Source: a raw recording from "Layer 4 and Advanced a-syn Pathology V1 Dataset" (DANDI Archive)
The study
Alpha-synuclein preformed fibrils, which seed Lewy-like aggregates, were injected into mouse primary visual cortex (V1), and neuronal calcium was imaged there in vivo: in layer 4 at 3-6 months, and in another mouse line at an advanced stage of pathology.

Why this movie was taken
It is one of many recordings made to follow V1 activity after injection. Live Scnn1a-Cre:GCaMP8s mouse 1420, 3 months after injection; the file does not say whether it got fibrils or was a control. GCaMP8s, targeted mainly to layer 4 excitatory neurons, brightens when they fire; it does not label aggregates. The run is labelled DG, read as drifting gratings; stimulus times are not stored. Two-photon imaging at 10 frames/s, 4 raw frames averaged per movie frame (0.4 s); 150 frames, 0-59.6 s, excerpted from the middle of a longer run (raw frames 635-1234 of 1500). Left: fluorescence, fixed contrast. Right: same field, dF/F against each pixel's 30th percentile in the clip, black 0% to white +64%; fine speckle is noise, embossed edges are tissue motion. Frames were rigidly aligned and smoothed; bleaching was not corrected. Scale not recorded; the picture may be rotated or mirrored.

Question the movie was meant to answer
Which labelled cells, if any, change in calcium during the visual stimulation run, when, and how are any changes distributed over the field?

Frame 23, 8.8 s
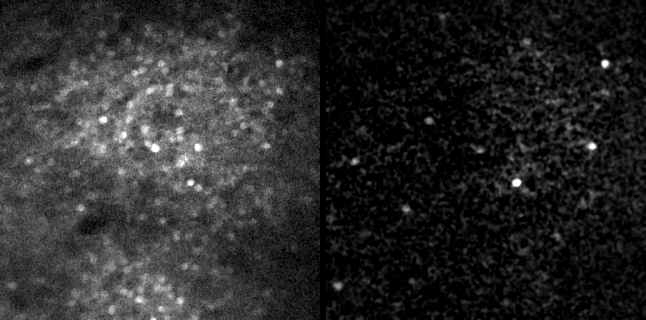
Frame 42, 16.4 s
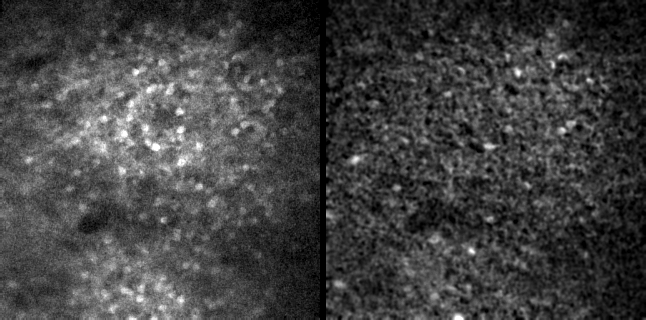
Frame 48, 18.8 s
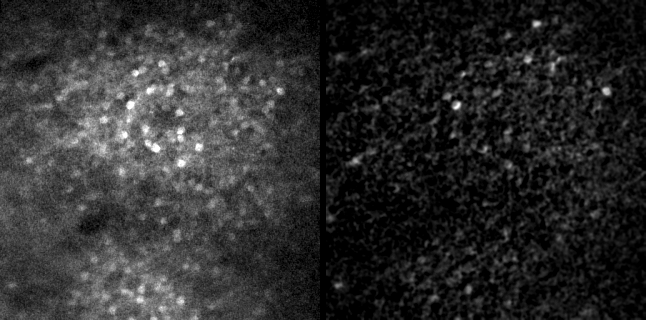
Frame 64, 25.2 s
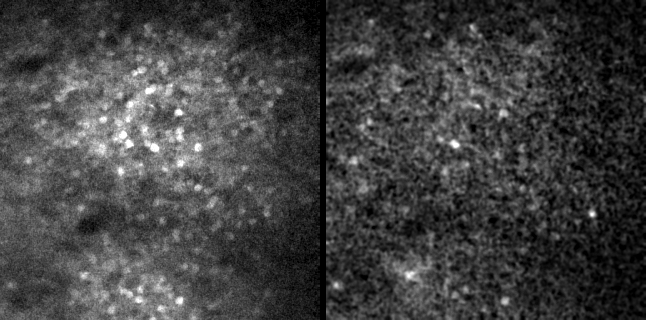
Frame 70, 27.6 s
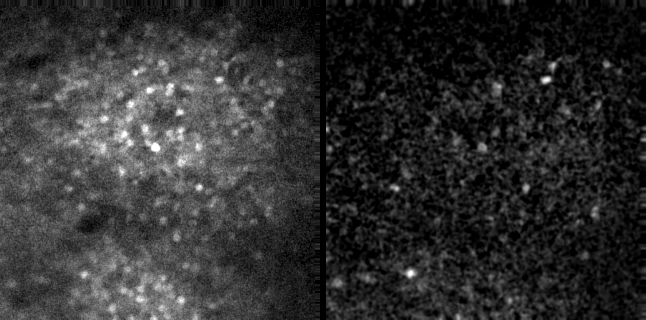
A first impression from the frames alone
The diffuse signal is not always uniform: the favoured side of the field changes. Seen: the diffuse dF/F is stronger on the flank away from the vessel-like patch at 6.8, 8.8, 11.6 and 32.0 s. It is stronger on the vessel side or in the middle, with the opposite flank dark, at 22.0, 25.2 and 45.6-46.0 s. At 46.4 s it is strongest on the main cluster's flank away from the patch. This qualifies the summary's statement that the diffuse signal is nearly uniform. Known: V1 is retinotopic, and cortical activity can travel as waves. Inference: a small spatially structured component could sit on the common signal, from retinotopic input, a travelling wave or local arousal effects. A tilt of the imaging plane during movement could produce similar gradients.

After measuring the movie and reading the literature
Background glow in visual cortex shifts between sides
The faint glow between nerve cells in mouse visual cortex mostly rises and falls together, but a small extra part (about 2%) keeps switching which side of the picture is brighter, and only some of that part could be tied to nearby active cells.

First, what could not be done: there is no z-stack, no stimulus or running record, no injection status, and only 0.4 s averages. The cause of the effect is therefore inferred.

Cells in this layer 4 targeted line sit in a glowing mesh of labelled processes. The first reader thought this glow was uneven and that the favoured side changed. With somata masked, that is true but small. One common signal carries 92% of neuropil variance in the main movie; the rest has SD 2.0% against 0.6% noise, and interleaved pixels agree on it. Its main axis runs left-right: above +2% in 25 and below -2% in 23 of 150 frames, with the sharpest switch near 6 s. Six of nine named frames hold, 11.6 s is weak, and 45.6 and 46.0 s are a middle patch, not vessel-side.

It repeats in 6 of 6 movies from 3 mice, including both spontaneous runs. Gratings are thus not required; fibrils cannot be judged. Gradients are also what the first components of any smooth, finite-range signal look like (inference).

Part of it is neural. A soma measure that cancels shared gain tracks the residual of tiles within 30 px in 6 of 6 movies (832 cells, r 0.035-0.101). Cells with events carry the link in 6 of 6; quiet cells show none in 5 of 6; it survives regression of motion proxies in 6 of 6, and pure-gain surrogates give none. But the link is weak. It clearly reaches 30-60 px in only 2 of 6 movies, whole-axis agreement occurs in 2 of 6, and quiet cells in rec_16238742 behave as focus change predicts. Contrast scales with the residual as gain or focus would. A fine-structure check used earlier proved unspecific and is withdrawn.

Could processing have made it? Rigid alignment can slide the vignette over tissue, and averaging can blur motion. Border, shift and template regressors predict 8% of the main axis out of sample, but up to 37% in another movie, and with a trend remove 18-29% of residual SD, so a contribution is likely. The fixed contrast and 30th-percentile display do not create it, since it was measured from the left panel with halves. The excerpt covers 60 of 150 s, so frequency over the run is unknown. No wave was resolved.

Nearest opened paper: PMC5519560, where layer 2/3 V1 neuropil is coherent but its correlation falls with distance. What is left here is a layer 4 targeted example. Verdict: a real, ordinary departure from uniformity, most likely local neuropil activity (65%), with tilt or focus the main rival (25%).

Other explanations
(1) Tilt, axial motion or alignment-shifted vignette: about 25% as main source; a partial contribution is likely. For: contrast slopes at or above 1; quiet-cell link in rec_16238742; motion/template proxies explain 35% of main PC1 in sample. Against: 8% cross-validated in main (23% rec_16239222, 37% rec_16239102, at or below zero in the other three); the cell link is carried by active cells and survives regression. No z-stack: not excluded.
(2) Noise, display threshold, baseline choice: under 3%; interleaved halves agree.
(3) Bleed or out-of-focus light from active somata: about 10% as main source. A stricter mask with pixel medians keeps the residual (r=0.87-0.95), but the cell link is short-ranged.
(4) Travelling wave: under 5% at resolvable speeds; no lag gradient in the main movie. Fast crossings are invisible at 0.4 s.
(5) Retinotopic grating input or arousal as the driver of the local activity: cannot tell; no stimulus or running times, weak periodicity (4 s, 34% of power, ACF at most 0.19), same structure in spontaneous runs.
(6) Haemodynamic absorption: not tested; the fast switch near 6 s (about -5% to +5% in two frames) argues against it as the main cause.
(7) Fibril pathology: not testable, injection status unknown.

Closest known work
Nearest: PMC5519560 (opened): V1 layer 2/3 neuropil, OGB and GCaMP6s, gratings. Same: neuropil highly coherent over the field, with correlation declining over distance (15% lower at 180-210 um than below 60 um, awake; the Figure 4A caption describes the plot). Differs: layer 2/3, noise correlations rather than momentary maps, no fibril study. Left as new: only that the departure is seen in a layer 4 targeted GCaMP8s line and as switching gradients; scale is unknown here, so decline per micron cannot be compared.
PMC7318612 (opened): axial shifts of several microns cause false intensity changes in V1 imaging during locomotion. Same: the main rival. Differs: boutons, with z-reference.
PMC8643497 (opened): S1 calcium imaging after striatal fibrils; neuropil corrected as contamination, no spatial neuropil result in the passages read.
PMC8632658 (not opened; search text): propagating waves, barrel cortex; no lag found here.

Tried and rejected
Fine structure of event maps, used in the first draft as evidence against gain: withdrawn. It repeats almost as well between blocks with small left-right change (r 0.36 against 0.41 in main; similar in 6 of 6 movies), so it is not specific to the gradients.
Contrast-gain test for tilt: does not discriminate.
Soma excess without gain correction (local r 0.25-0.35): pure gain could give it; replaced.
Axis-level soma test: positive in 2 of 6 movies only; gain added on top of the real data left r at 0.12 in main and 0.34 in rec_16239232.
Active cells per side in chosen windows: 11% right, 6% left at 6.4-8.8 s; 4% and 8% at 24.8-25.6 s; opposite at 21.2-22 s (4% right, 0% left, while the neuropil favoured the left). Too few cells.
Rise/decay asymmetry: weak (median skew 0.10, 65% of tiles). Stimulus periodicity: no clear lock. Lags: no gradient in main; in other movies up to 0.018 s per tile (rec_16239232), still far below a frame. First motion script failed and was rerun.

